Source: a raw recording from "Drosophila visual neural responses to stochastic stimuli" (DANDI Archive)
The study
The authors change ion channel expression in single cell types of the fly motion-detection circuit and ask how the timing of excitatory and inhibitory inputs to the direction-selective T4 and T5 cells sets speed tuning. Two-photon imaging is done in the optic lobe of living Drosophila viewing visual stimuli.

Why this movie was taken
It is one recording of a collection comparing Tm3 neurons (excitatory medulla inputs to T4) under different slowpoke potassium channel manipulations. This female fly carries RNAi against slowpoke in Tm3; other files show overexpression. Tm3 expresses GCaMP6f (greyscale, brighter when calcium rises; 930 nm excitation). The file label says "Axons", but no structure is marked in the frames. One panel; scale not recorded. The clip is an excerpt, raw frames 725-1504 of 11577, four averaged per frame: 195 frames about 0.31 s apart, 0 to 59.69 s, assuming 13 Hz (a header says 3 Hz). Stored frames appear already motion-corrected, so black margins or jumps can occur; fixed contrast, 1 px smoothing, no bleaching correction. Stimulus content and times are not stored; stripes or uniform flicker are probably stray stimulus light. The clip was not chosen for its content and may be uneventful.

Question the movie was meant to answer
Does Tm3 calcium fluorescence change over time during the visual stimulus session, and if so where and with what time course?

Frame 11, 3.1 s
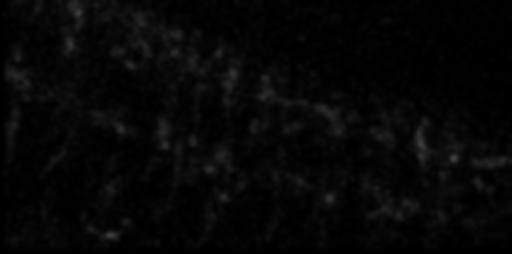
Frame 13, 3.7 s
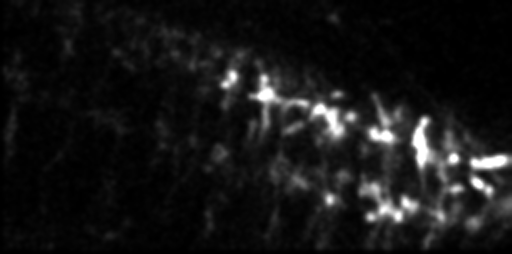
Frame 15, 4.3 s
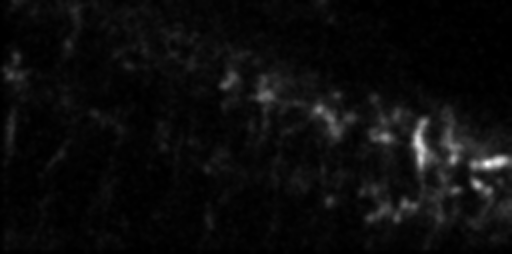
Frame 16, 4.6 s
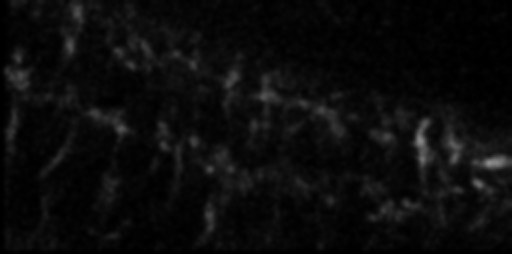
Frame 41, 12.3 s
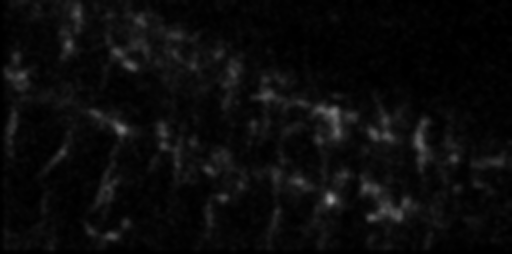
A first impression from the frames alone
The response sequence appears to repeat after about 39.1 s (127 frames), pointing to a repeated stimulus the notes missed. Seen: the edge-half onset at 3.4 s, its strong response at 3.7 s, the late edge-half decay at 4.3 s and the far-half handover at 4.6 to 4.9 s recur in nearly the same arbors at 42.5, 42.8, 43.4 and 43.7 s. The notes give further pairs with the same offset: branch beyond the bend at 5.2 and 44.3 s, middle response near 12.9 and 52.0 s, far-half dimming at 14.2 and 53.2 s, edge-only response at 14.8-15.1 and 53.5-54.2 s. Inference: the fly probably saw the same sequence twice, so most events are stimulus-locked rather than spontaneous. The column order becomes interpretable and two trials can be compared inside one clip. This revises the statement that no response before 54.8 s can be tied to a stimulus; it can be tied to a repeat, though not to its content.

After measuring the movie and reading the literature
Fly visual neurons replay the same response twice
In one fly, about 16 seconds of activity in motion-circuit neurons recurs 39 seconds later in the same places and order, and stray light outside the tissue recurs with it, so the fly was almost certainly shown the same pictures twice.

What cannot be tested comes first: no stimulus log, no full 11577-frame recording and no readable source paper. The claim rests on one repeat, two passes, in one fly.

Tm3 neurons carry brightness increases to the motion-detecting T4 cells, and neighbouring columns look at neighbouring points. The same stimulus shown twice should drive the same arbors in the same order. That is what is seen. Frames 1-51 recur as frames 128-178: over 205 tissue blocks the template correlates 0.937 at a lag of 127 frames, against 0.69 or less at any other lag. That lag is 39.1 s if the 13 Hz rate is right. In 172 of 205 blocks the best lag falls within one frame of 127, and 198 exceed 0.5. Peaks at frames 13, 43 and 50 return at 140, 170-171 and 177 (pictures). The later events without the strong first flash still give 0.863.

Some measurements are less kind. A general whole-clip statistic is only borderline against shuffling (p=0.049). There are smaller peaks at lags near 33, 69 and 100 frames, so the sequence may contain related units of about 10 s. The passes differ in size: half-field event peaks in the second are 0.83-1.36 of the first. And frames 52-127 have no partner, so the reader's "most events are stimulus-locked" is shown only for the 51 paired frames.

The deciding evidence lies outside the brain. Faint corner light, separately timed, peaks at frames 19 and 44 and again at 146 and 171, exactly 127 later, with template correlation 0.974. It still repeats after tissue signal is regressed out at several delays (0.89), and tissue still repeats after the light is regressed out (0.929). Spontaneous activity would not do that. The light is too weak to make the arbor signals: all 205 blocks rise more than it does. At frame 179 the corner light jumps to 4.5 times its earlier mean as the match ends.

Processing is an unlikely source. Averaging four frames and smoothing by one pixel blur detail but cannot create a distant repeat; paired frames are not copies; the stored motion correction leaves small shifts. Excerpting does limit us to one repeat, and saturation may exaggerate the likeness of the strongest peaks.

Inferred, not shown: the light comes from the screen, the stimulus was a preliminary probe such as moving edges, and frame 179 begins the main stimulus. PMC13211874 describes opening T4/T5 recordings with four-direction edges, and PMC8371135 measures reproducibility over repeated trials. Five later clips, four with a 10 s cycle, do not show this lag as their best, but cannot test the early stage.

The reading is right but ordinary. It says nothing about slowpoke.

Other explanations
1. Chance recurrence of spontaneous activity: about 1%. Against: corner light repeats independently at the same lag. 
2. Duplicated or spliced frames: under 1%. Against: paired frames differ in noise and amplitude.
3. Stray light produces the apparent calcium repeat: under 1%. Against: the corner light spans 0.001-0.007 of full scale, while all 205 tissue blocks rise by more than that (median 0.14), and the repeat survives regression.
4. Periodic movement or focus change moving both signals: about 2%. Against: small shifts and stable quiet baselines, 0.93-1.01. Axial motion was not measured directly.
5. Related but not identical stimuli, or a repeating unit of about 10 s: about 10% as a partial account. For: side peaks at 32-35, 69 and about 100 frames, a 10 s cycle in four other clips, and pass-to-pass amplitude changes up to 36%. Against: lag 69 gives 0.650 against 0.937, and the light at its best non-adjacent lag gives 0.648 against 0.974.

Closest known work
PMC13211874 (opened in passages) is nearest: T4/T5 calcium recordings 'always started by showing ON and OFF edges moving into four directions' for automated ROI selection. Same circuit and a similar opening edge stimulus; differs in laboratory and cell type, and the passages do not report this 39 s repeat.
PMC8371135 (opened in passages): stimulus sequences repeated for four to five trials, with a quality index for reproducibility across repetitions. Same principle, repeated stimuli giving reproducible responses; differs in cells (mainly OFF-pathway inputs) and in having known stimulus timing.
PMC9474608 (source): could not be opened.
Left as new: only the timing of the repeat in this particular file, which is a fact about the recording, not new biology.

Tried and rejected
Whole-clip shuffled-block null: borderline only (p=0.049). Sliding pass 2 against pass 1: at most 0.127. Same lag in five other movies: not the best in any; removing the mean cycle left residual lags of at most 0.25. Matching the dim tail of rec_15982611 to the main movie's light: several offsets fitted equally (0.82-0.88), so no conclusion. My first off-tissue mask included small patches near tissue, so I rely on the far corner. My earlier claim of nearly unchanged amplitudes was too strong and is withdrawn. Four recalled papers were not open.

